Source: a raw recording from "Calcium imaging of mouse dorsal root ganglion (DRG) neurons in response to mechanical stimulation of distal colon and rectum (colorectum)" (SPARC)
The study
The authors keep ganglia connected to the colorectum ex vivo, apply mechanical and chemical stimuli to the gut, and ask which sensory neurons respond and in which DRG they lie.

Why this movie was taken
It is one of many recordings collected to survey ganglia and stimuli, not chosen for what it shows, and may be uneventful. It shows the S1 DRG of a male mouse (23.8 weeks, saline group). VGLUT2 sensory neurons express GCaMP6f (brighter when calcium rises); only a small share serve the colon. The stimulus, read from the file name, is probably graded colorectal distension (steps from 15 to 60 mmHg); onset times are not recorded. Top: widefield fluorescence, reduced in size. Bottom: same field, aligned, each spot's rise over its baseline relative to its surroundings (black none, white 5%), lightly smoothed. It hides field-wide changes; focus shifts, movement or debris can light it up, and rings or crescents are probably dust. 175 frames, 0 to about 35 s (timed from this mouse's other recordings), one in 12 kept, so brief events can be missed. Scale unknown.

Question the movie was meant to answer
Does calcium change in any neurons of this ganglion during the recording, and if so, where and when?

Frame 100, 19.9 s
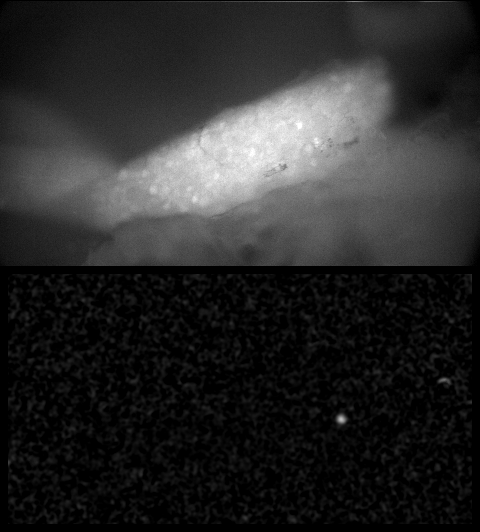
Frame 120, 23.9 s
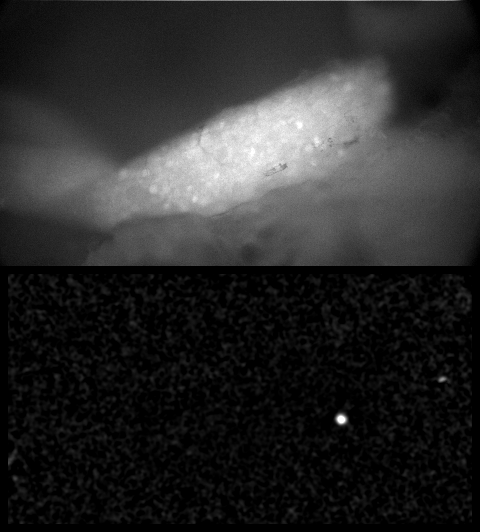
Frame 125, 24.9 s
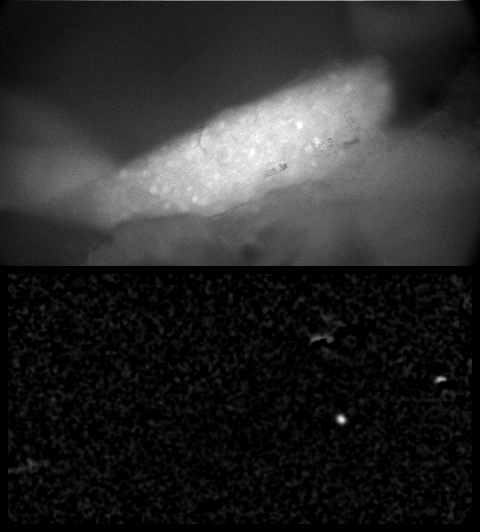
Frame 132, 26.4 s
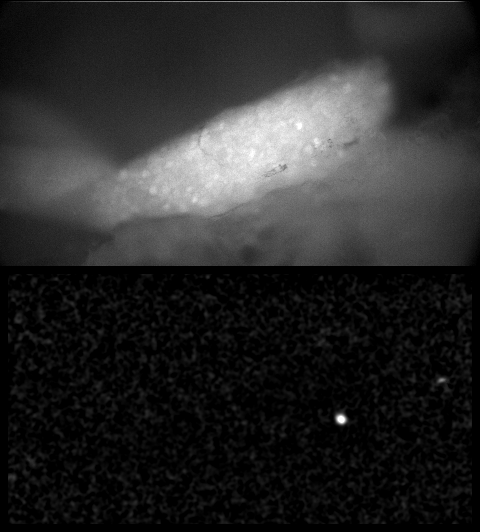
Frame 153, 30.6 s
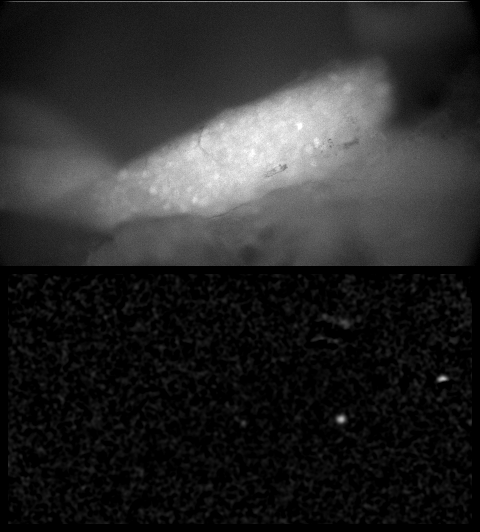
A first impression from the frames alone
A single S1 neuron fires strongly in two bouts that follow only the third and fourth tissue shifts. Seen: a fixed, round, soma-sized signal appears at 19.3 s, about half a second after the third shift. It levels off near 15% above rest, falls to about 6% around 25.1 s as the tissue returns, climbs again with the fourth shift and sinks into the mottling by 33.2 s. Neighbouring bright somata barely change, so focus and movement are poor explanations. Known: high-threshold colorectal afferents are recruited only at higher distension pressures. Inference: the shifts mark rising pressure steps and this cell is such an afferent. Its quiet in shifts 1 and 2, against weak rises in the other distension recording, suggests a threshold that varies between runs.

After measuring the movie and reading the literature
One ganglion cell, different stretch responses in two runs
One nerve cell in a mouse S1 ganglion fired strongly in the last two of four apparent gut-stretch steps in both runs opened, but in only one of those two runs did it also answer the first two steps weakly.

What cannot be tested comes first: there is no pressure log, no nerve block and no record of run order. Pressure, peripheral origin and the cause of any change are inferences.

An S1 ganglion holds few neurons that serve the colon. Here one small soma at its lower edge rises at 19 s to 14% above rest, falls to about 6% near 25.1 s, rises again to 13% and fades. The signal is a fixed round disc in the raw panel, its surroundings stay flat, and the highest of 300 other sites averages below 0.7% in either bout. Frame averaging or the processed panel could not have made it. The observation is confirmed: one cell, two bouts.

The tissue shifts about every 6.5 s, as published 5-s steps with gaps would give. The bouts fall in the third and fourth periods. Displacement does not grow with step number, and the second bout sags early, so a simple rise with pressure is not shown.

The high-threshold label holds only in part. In the other distension run the same spot answers all four periods, with peaks near 5, 7, 18 and 28%. None of 300 sites matches its two weak responses, which are concentric with the strong ones.

Does the response really differ between runs? The soma is blurrier in the main movie. Scaled by the third step, weak responses should average about 2%; 0.47 and 0.15% were seen, and at most 0.3% of injected sites fell so low. Scaled by the fourth step, 3.3% and 0.7% did. The difference is likely, but it is one run against one, and step 1 in the main movie sits slightly above most sites. The two files are unlikely to be one trial in two planes.

The cell also fires in both fluid-flow runs. In one, a quiet cell shows a clear rise after the shift (above all 300 sites). In the other, transients precede flow and their rate does not increase, only their size. The fitted-flux measure does not detect the clearer one. Shear drive is therefore plausible, not shown.

The best account is a mechanosensitive, probably colorectal neuron with a graded, steep response and variable recruitment at low steps. Gut tone, run order or sensitisation could each explain the variation; none is tested.

The source paper defines the classes but, in the text read, reports neither this cell nor repeat-to-repeat change. The nearest survey, PMC6513768, found no shear-plus-distension cells in S1. Graded and high-threshold responses are well known. This is one cell in one mouse, useful as a warning about classifying from a single run. Randomised, repeated steps with a pressure log would settle it.

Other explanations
1. A fixed high-threshold muscular afferent, as the first reader proposed (about 15%). For: no soma-shaped response in main steps 1-2. Against: responses in steps 1-2 of Lyr1_2; firing in shear runs. The published HT-muscular class answers 30, 45 and 60 mmHg, so silence at step 2 would not fit it if steps are 15/30/45/60.
2. Focus or neuropil dilution makes the run difference (about 15%). For: soma blurrier in Lyr0 (sigma 3.15 vs 2.35 px); under the harsher 0.34 scaling the step-1 difference is marginal (3.3%). Against: step 2 still differs (0.7%), and step 3 is similar in both.
3. Lyr0_2 and Lyr1_2 are one trial filmed in two planes (about 5%). For: the rig can do this; movements look alike with about 2 s lag. Against: movement correlation at best lag only 0.43; step-4 responses differ in shape and size.
4. Two superposed cells in different planes (about 5%): not excluded.
5. Spontaneous firing matching the steps (about 3%). For: transients before shear in Lyr0_3. Against: step-timed in 2 of 2 distension runs.
6. Focus or motion artefact (<2%): stable disc, flat annulus, site null.

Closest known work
Nearest, PMC6513768 (opened, passages and Results): same laboratory, preparation and stimuli; 791 afferents; S1 had mucosal, LT and HT muscular cells, no muscular-mucosal cells. Same: S1 soma, graded distension, GCaMP6f. Left as new: one S1 soma whose step profile differed between two runs, and possibly shear plus distension responses in S1.
PMC7991386 (opened): same protocol and classes; no run-to-run change found in the parts read.
PMC6288476 (review, passages opened): pelvic muscular/mucosal afferents are about 25% of mechanosensitive pelvic fibres and high-threshold afferents respond above 40 mmHg; run-to-run change in one soma not treated in those passages.
PMC4983623, PMC4676135 (search only, not opened): colonic afferent distension.

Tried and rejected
Plain phase correlation failed on a library argument and was replaced. Treating the two layers as simultaneous: tested by lagged movement and soma correlation, rejected. Main blips at 6.4 and 8.5 s as weak responses: rejected by shape, though the step-1 mean is at the 99.3rd site percentile.
Results against my reading: the fitted soma flux in Lyr1_3 (11.3 mean, 28.4 peak) stays inside its null (18.8, 49.5), so the shear response there rests on the ratio measure. The ratio mean over the whole Lyr0_3 shear window (0.16%) is below the site 99th percentile (0.57%). Peak rate does not rise at shear onset in Lyr0_3 (0.58/s before, 0.42/s after) and hardly in Lyr1_3 (0.26 to 0.32/s); only size rises (early mean +0.92% and +2.47%, site percentiles 99.3 and 100).
Step-locked patches in the L1 movies were not pursued, as they are many and may be movement. Searches found no report of this run-to-run change.

